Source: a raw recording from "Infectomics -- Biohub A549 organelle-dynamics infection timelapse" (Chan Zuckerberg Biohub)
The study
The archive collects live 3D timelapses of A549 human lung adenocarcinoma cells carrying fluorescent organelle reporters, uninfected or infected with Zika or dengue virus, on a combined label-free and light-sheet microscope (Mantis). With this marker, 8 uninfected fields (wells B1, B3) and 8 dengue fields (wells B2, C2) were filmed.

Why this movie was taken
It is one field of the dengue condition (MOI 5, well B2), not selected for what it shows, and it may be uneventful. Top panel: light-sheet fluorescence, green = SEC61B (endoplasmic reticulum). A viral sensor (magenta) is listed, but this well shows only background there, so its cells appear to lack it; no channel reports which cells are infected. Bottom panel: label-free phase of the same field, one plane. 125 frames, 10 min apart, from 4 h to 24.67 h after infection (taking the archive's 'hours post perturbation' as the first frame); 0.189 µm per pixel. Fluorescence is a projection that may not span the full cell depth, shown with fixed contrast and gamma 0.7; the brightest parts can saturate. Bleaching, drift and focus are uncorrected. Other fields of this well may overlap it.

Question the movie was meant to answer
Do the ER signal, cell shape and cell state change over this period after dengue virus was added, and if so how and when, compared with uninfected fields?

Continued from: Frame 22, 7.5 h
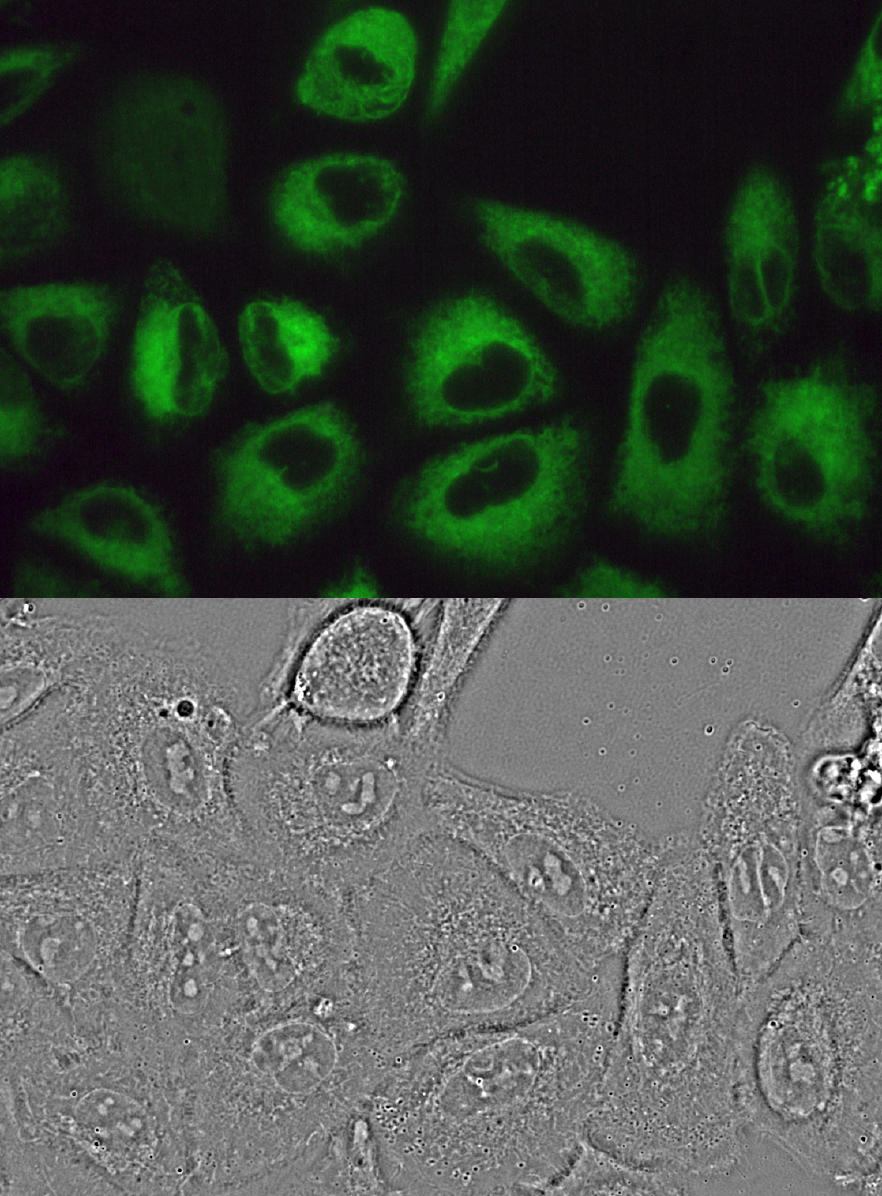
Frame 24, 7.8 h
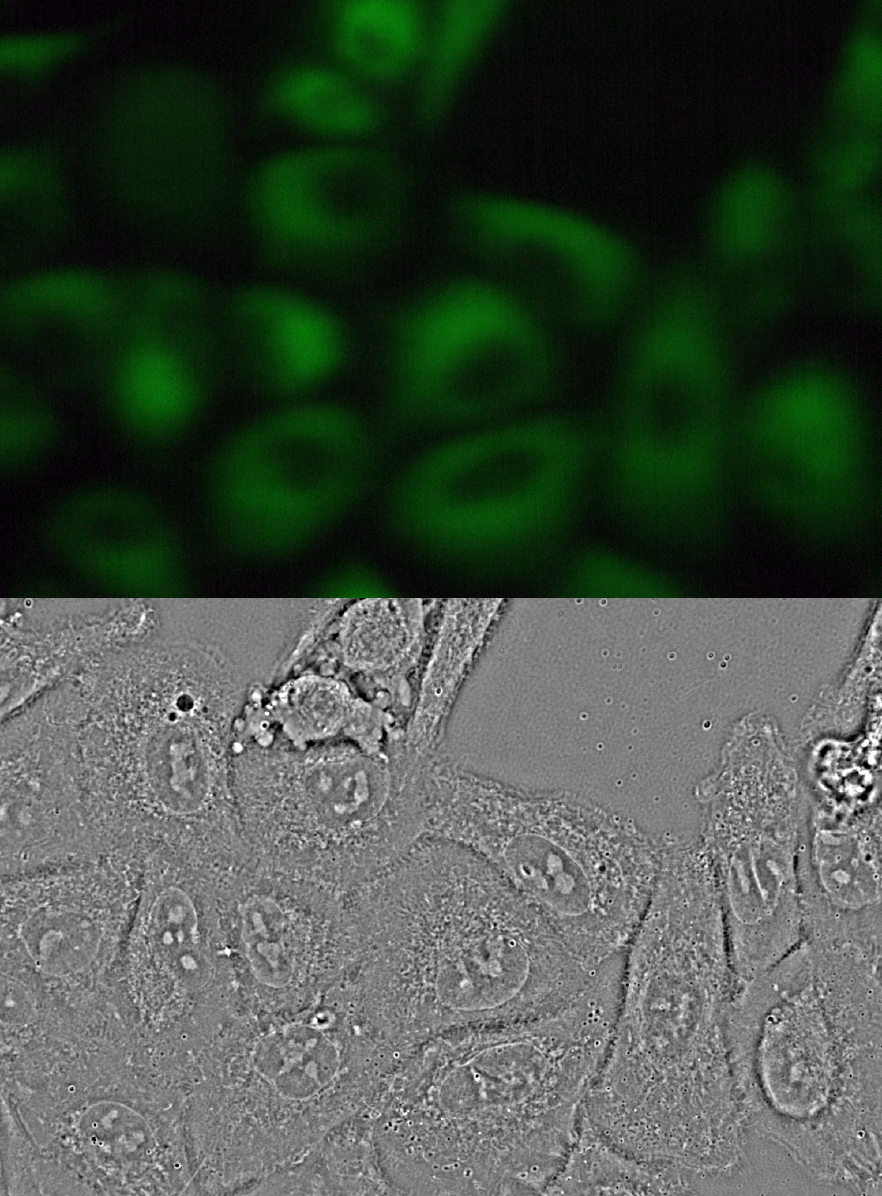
The rounded cell at the gap was in mitosis, as suspected at 7.5 h. By 7.7 h its ER had closed in around a small, lobed central clearing, presumably holding the condensed chromosomes. By 7.8 h it had split into two touching daughters, about half an hour after it rounded. Both inherited SEC61B-bearing ER. The lower daughter is ringed by small refractile blebs, probably from the contractile cortex during cytokinesis and early spreading, as in the first division. Death remains possible if the blebbing persists. This third division in under four hours shows that cycling continues.

The earlier mid-sheet daughters had smoother, nearly continuous nuclear rims at 7.7 h and have well-defined nucleoli in phase at 7.8 h, consistent with maturing interphase nuclei. Intranuclear SEC61B lines in two neighbouring cells persisted to 7.7 h, supporting envelope folds.

The sheet-wide ER blur at 7.8 h is light-sheet defocus, since phase stays sharp, so neither ER loss nor a dengue effect can be inferred.

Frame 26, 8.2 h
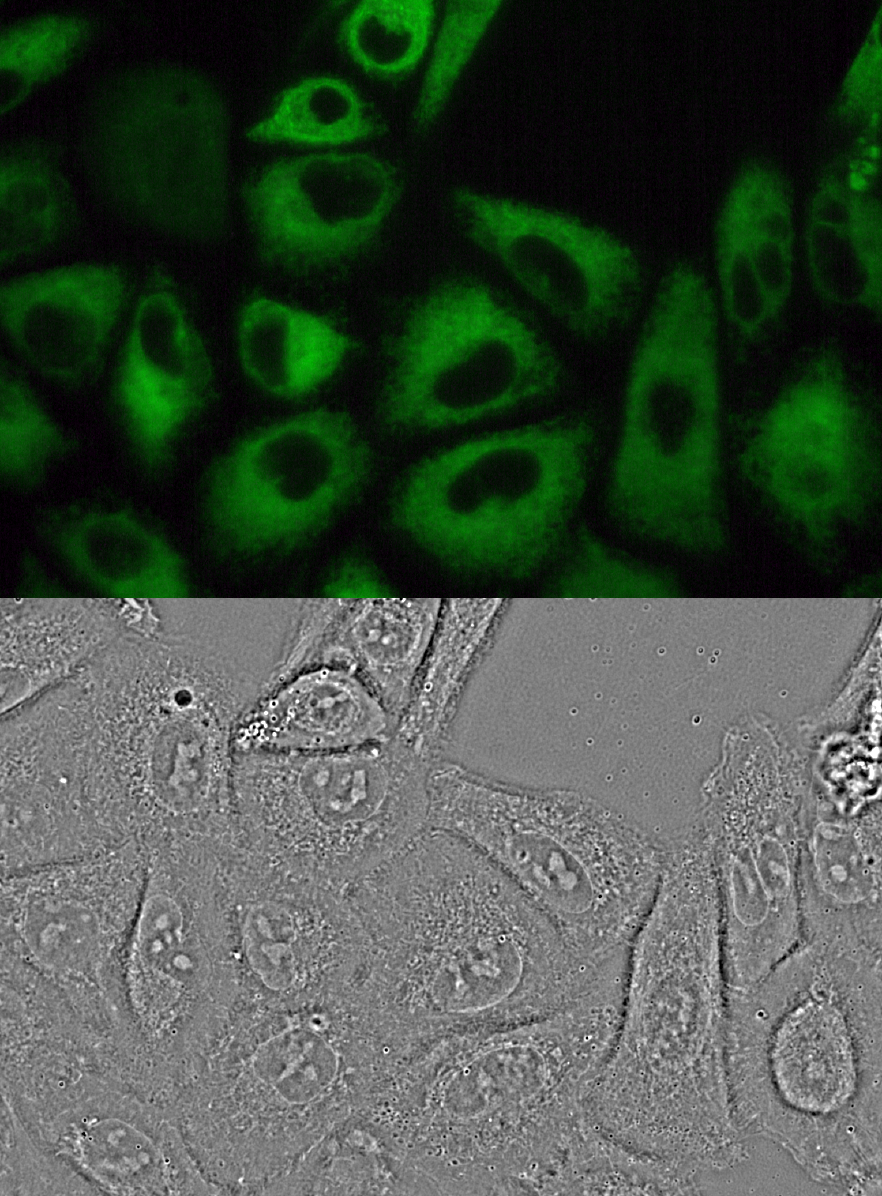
The divided cell at the gap is completing mitotic exit, and its lower daughter has survived. The blebs around that daughter subsided by 8.0 h, leaving a smooth, tapered cell with granules gathered at one tip. This fits cortical contractility relaxing after cytokinesis and makes the death alternative unlikely. By 8.2 h both daughters show nucleoli in phase and ER around a clear nuclear space with a SEC61B-positive margin, so the envelope has probably largely closed and nucleolar reassembly is under way.

Next to the multinucleate cell, another cell may be entering mitosis: its centre has become a compact, granular oval with a complete dark edge and no clear nucleoli, while its ER clearing shrank and became veiled after 8.0 h. It has not visibly divided, and a shifted optical section could contribute.

Elsewhere, the ER network is intact again, confirming that the 7.8 h blur was defocus. Infolded nuclear margins persist, and refractile debris with SEC61B-positive globules remains beside the gap. No shared ER change points to dengue.

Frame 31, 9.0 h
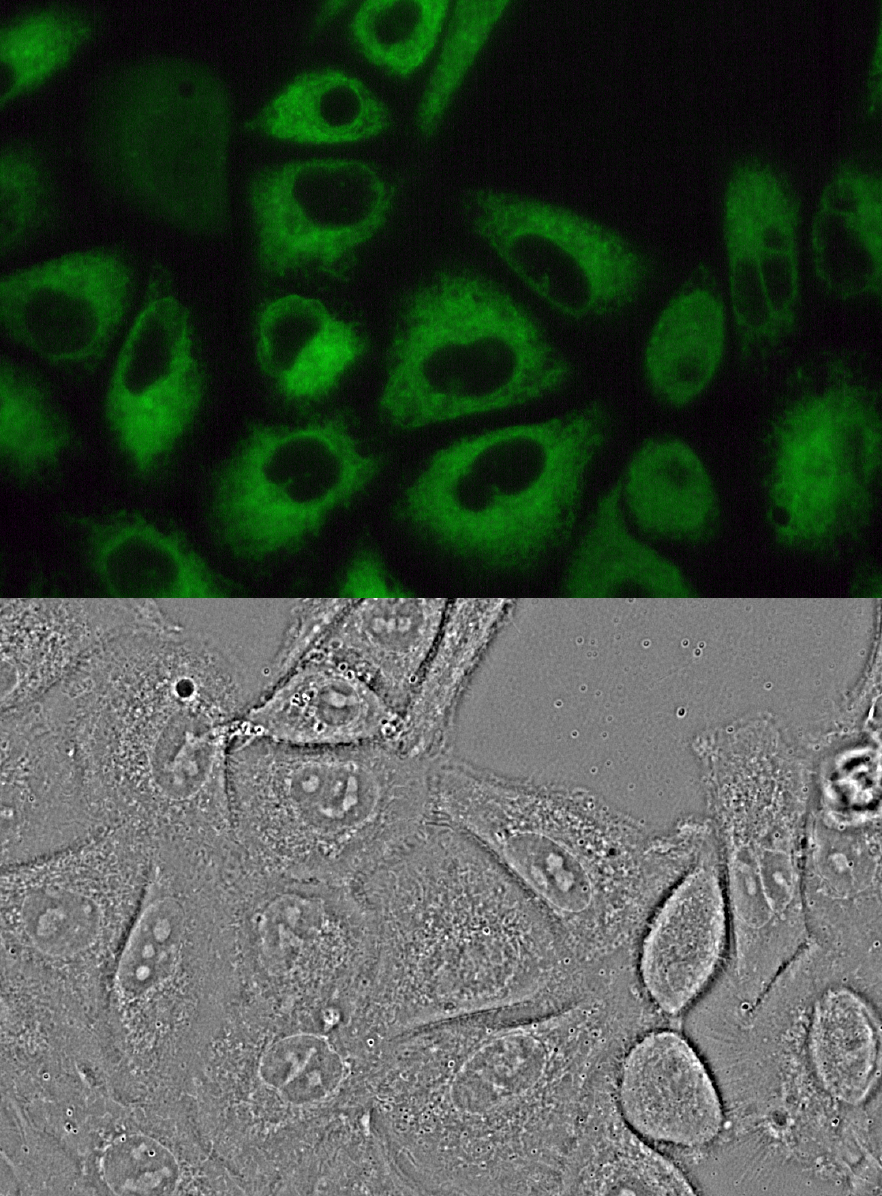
The tall cell beside the multinucleate neighbour has gone through mitosis, the fourth division seen since filming began. Its nuclear clearing was already ragged at 8.2 h. By 8.3 h its sides had drawn in and SEC61B-positive membrane crossed the clearing, suggesting envelope breakdown. At 8.5 h only a small, irregular ER-poor area remained, presumably around the chromosomes. A waist appeared by 8.7 h, as a contractile ring would produce, and by 8.8 h two round daughters lay apart along the mother's long axis. A thin bridge still joins them at 9.0 h, probably before abscission. The upper daughter is tapering, and small clearings are reappearing in both, probably re-forming nuclei.

The nearby cell suspected of mitosis at 8.2 h has not divided. Its oval has lost its strong dark edge while its peripheral ER stays spread, so that reading is now unlikely; a raised cell centre may explain it.

The debris beside the gap has compacted further. Other cells keep their ER networks and nuclear infoldings, with no shared change suggesting dengue.

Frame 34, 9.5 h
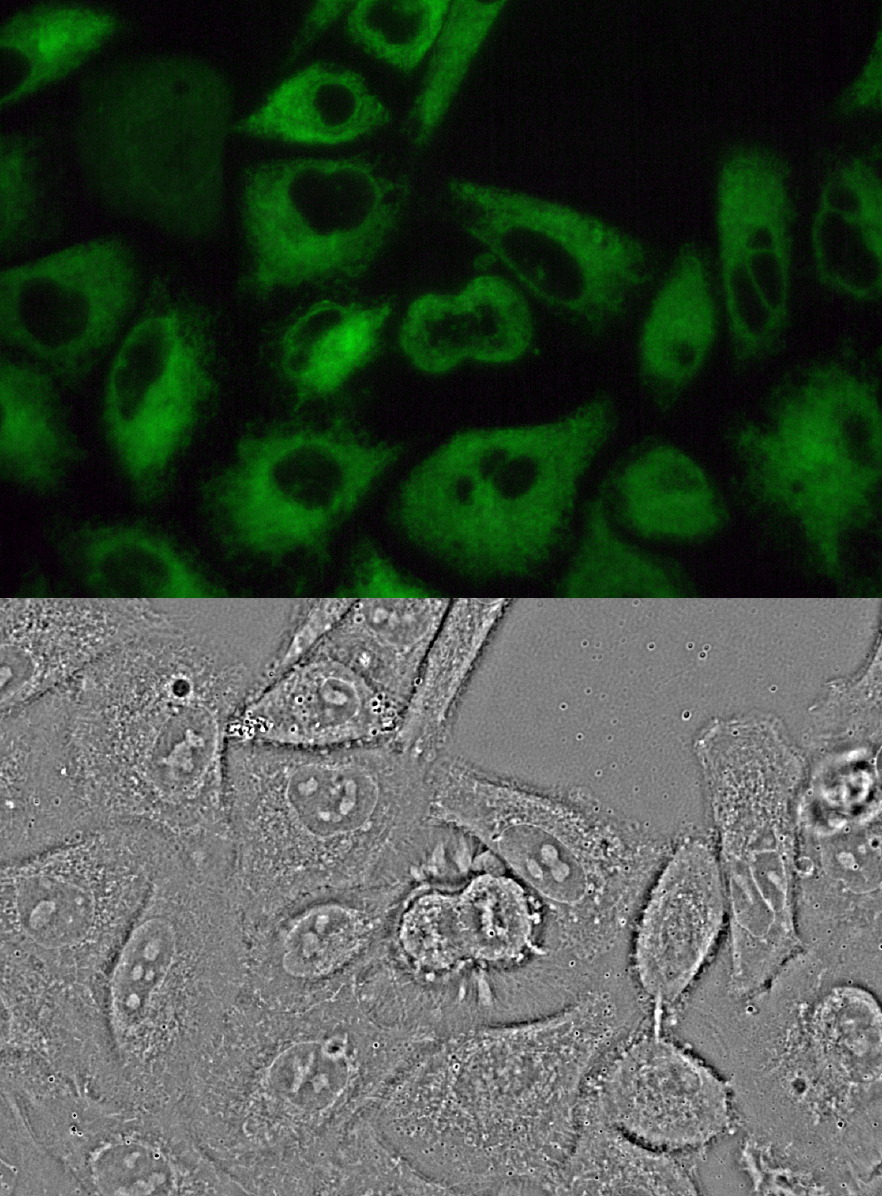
A fifth cell in this field is dividing, and it has gone from spread interphase shape to cleavage within half an hour. At 9.0 h it was still flat with a smooth nuclear rim, although its nucleus was already indistinct in phase. By 9.2 h it had rounded among radial retraction fibres, with SEC61B strands crossing a broken clearing, as expected when the envelope breaks down. At 9.3 h ER surrounded a small, ragged clearing, and by 9.5 h a furrow pinches the cell. The clearing is now hourglass-shaped and continuous through the waist, so separation is incomplete; the chromosomes have probably moved to its two ends. Its rough, blebbing surface fits cortical contraction.

The fourth pair remains joined by a longer, thinner bridge while both daughters flatten, supporting delayed abscission.

Below the dividing cell, a neighbour's lobed clearing has split and its nucleus has faded in phase. This may be mitotic entry, but it has not rounded, so a shifted optical section remains plausible. Nothing specifically indicates dengue.

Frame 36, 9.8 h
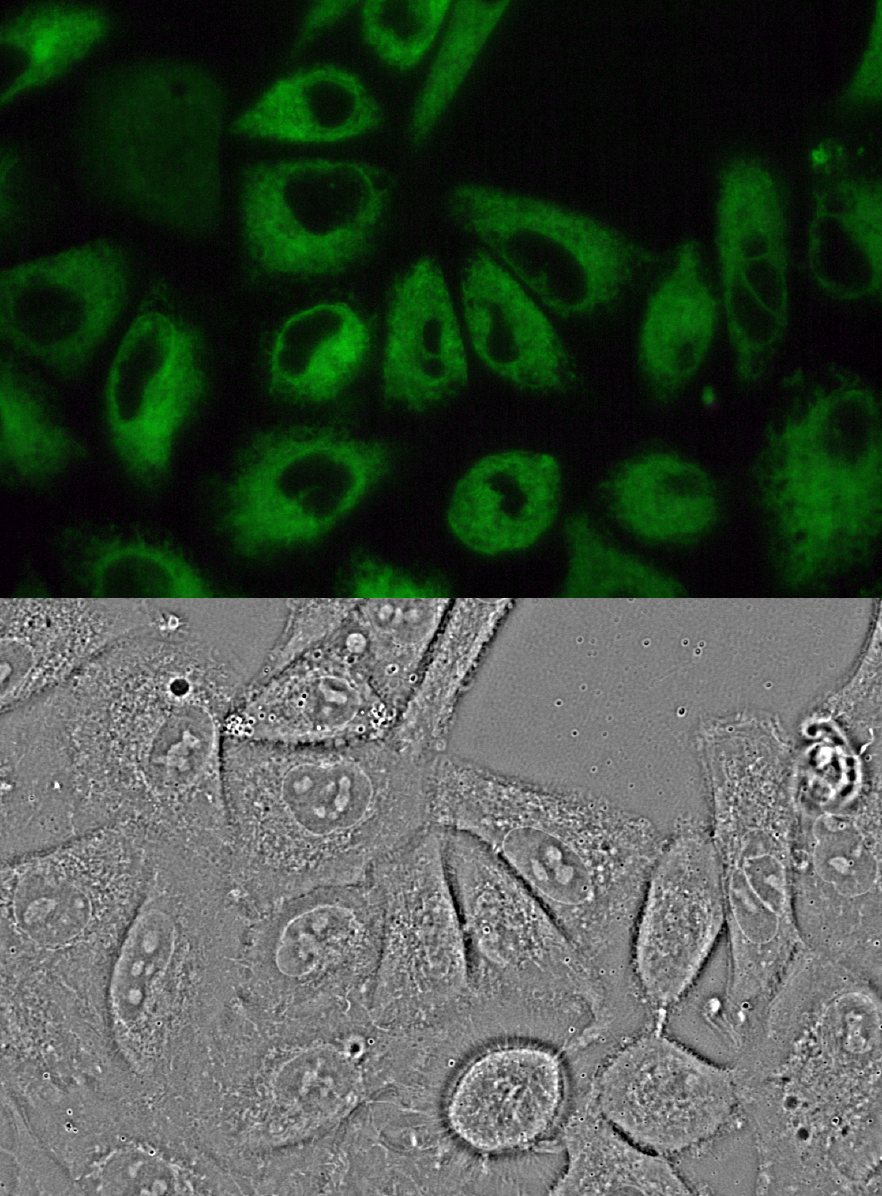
The fifth dividing cell has finished separating, and the neighbour below it has entered mitosis, confirming the suspicion at 9.5 h. By 9.7 h the furrow had split the fifth cell into two daughters that had already lost their blebs and begun flattening. By 9.8 h they are tapered, with smoother-edged clearings crossed by SEC61B strands, which suggests that ER membrane is gathering around decondensing chromatin.

The neighbour, still spread at 9.5 h, contracted within ten minutes, leaving an ER-rich tip where it was pulling in its pointed process. It is now round and fringed by fine retraction fibres. Its separate clearings gave way to one ragged, ER-poor centre, consistent with envelope breakdown and chromosomes gathering in prometaphase.

The fourth pair's bridge looks shorter but persists, so abscission is not established. A small SEC61B-positive fragment beside them matches a refractile body in phase, probably cell debris of unknown origin. This sixth mitosis shows continued cycling, with no dengue-specific ER change.

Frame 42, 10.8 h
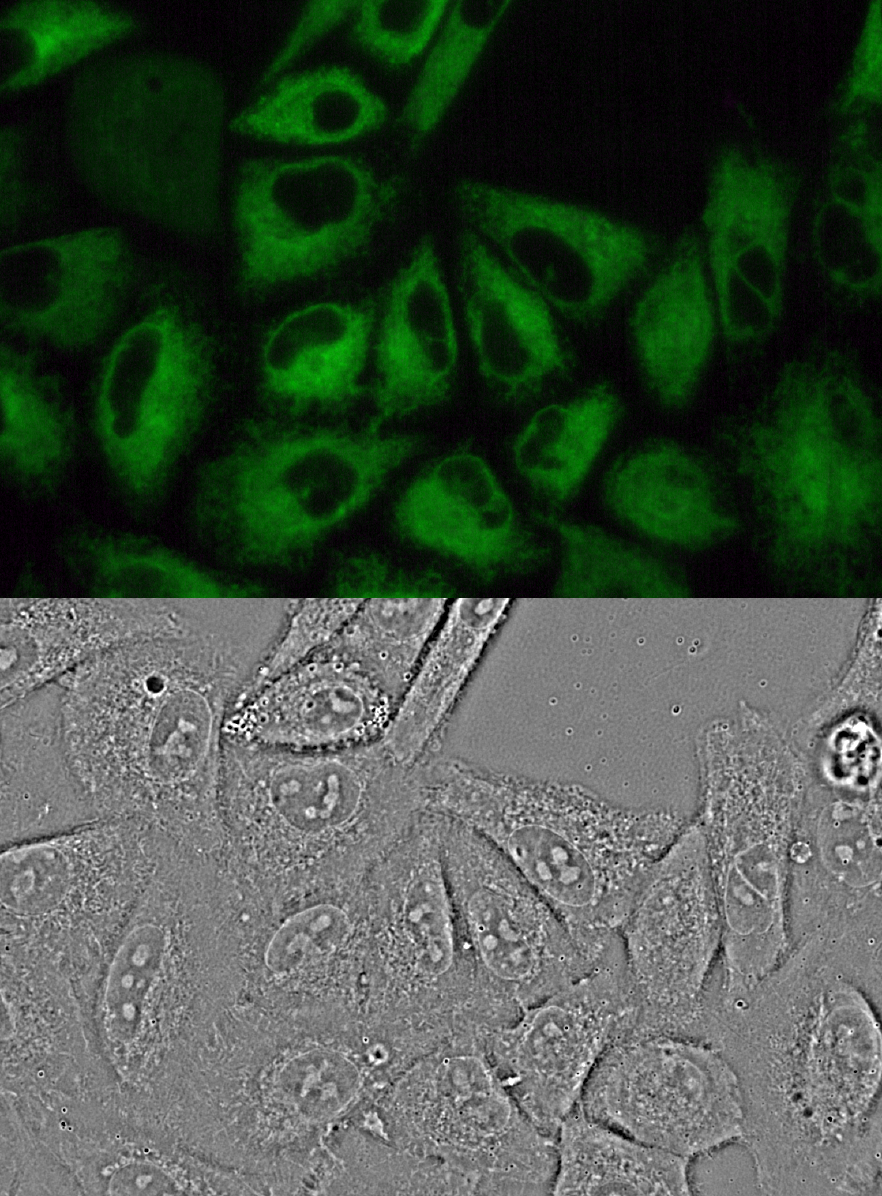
The sixth mitosis has completed, and its daughters are rebuilding nuclei that look lobed or partitioned. By 10.0 h the round cell had split into two blebbing daughters, and ten minutes later they were smooth and flattening. At 10.2 h each showed several small ER-poor clearings near the cleft rather than one. These enlarged and partly merged, but SEC61B-positive partitions remain at 10.8 h, although nucleoli are already visible in phase. ER membrane probably closed around chromosome groups that were not tightly clustered, leaving lobes, deep folds or micronuclei. The mother's lobed, subdivided nucleus may have predisposed them to this, but no chromatin marker can show missegregation.

The fifth pair gained nearly continuous nuclear rims by 10.2 h and now has clear nucleoli, while one daughter keeps an internal envelope line. The fourth pair's bridge faded after 10.2 h and is no longer visible, so abscission is likely. Interphase neighbours keep their ER layout, with no shared change pointing to dengue.

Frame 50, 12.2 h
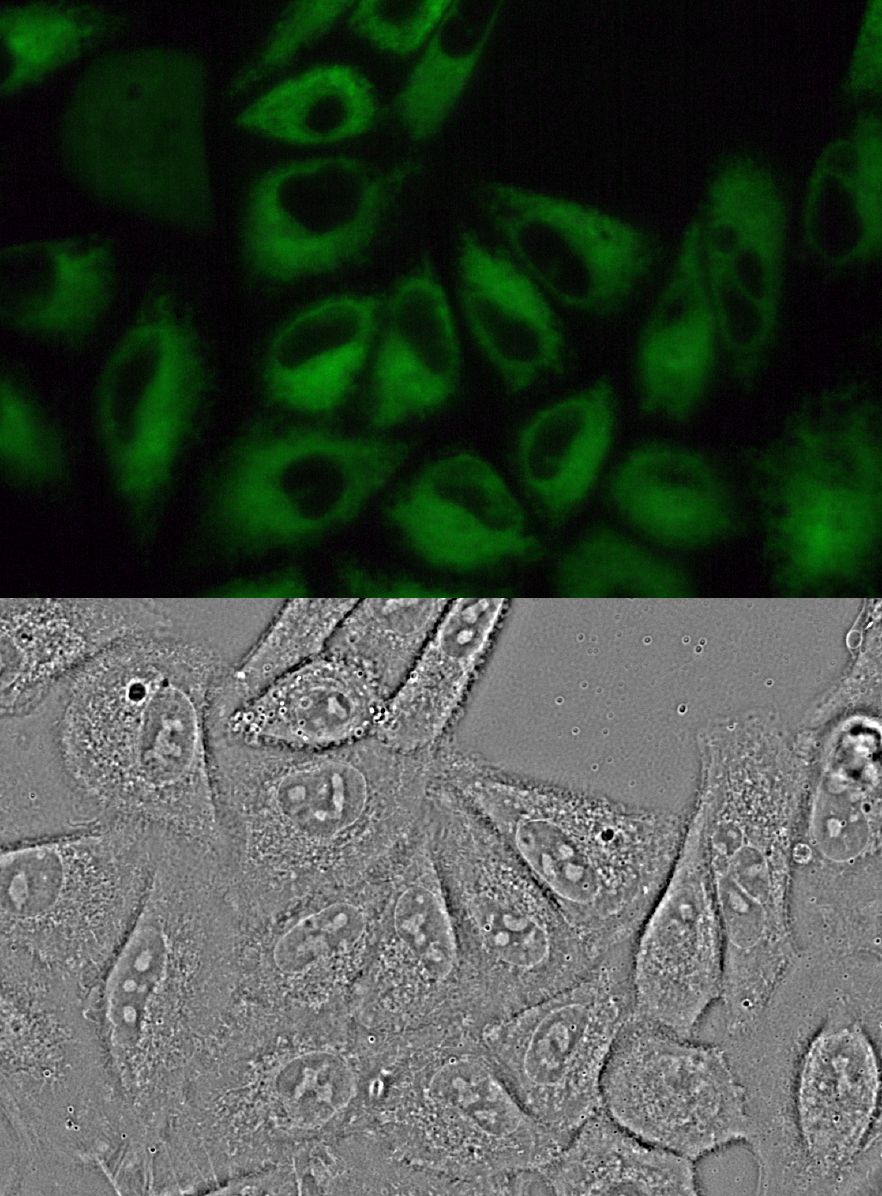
The sheet stays in interphase, with no new rounding or cleavage since 10.8 h. After six divisions in under six hours, a pause this short in a single field does not show a cell-cycle block.

The sixth pair's nuclei are becoming more unified. By 12.0 h their SEC61B-bounded compartments have opened into larger single clearings crossed by fainter lines, which favours lobed, folded nuclei over separate micronuclei. The upper daughter of the fourth pair has lengthened beside the multinucleate cell, whose nuclear compartments now lie in a row in both channels, probably because they shifted or turned.

Near the frame edge, a cell's centre again has a compact, dark-edged outline, but its nucleoli and spread ER persist, supporting a raised centre rather than mitosis. The refractile debris again caps its neighbour's nucleus, leaving engulfment unresolved.

Tubules and nuclear rims were intact at 12.0 h; the 12.2 h softening is probably defocus. No shared ER condensation or loss points to dengue.

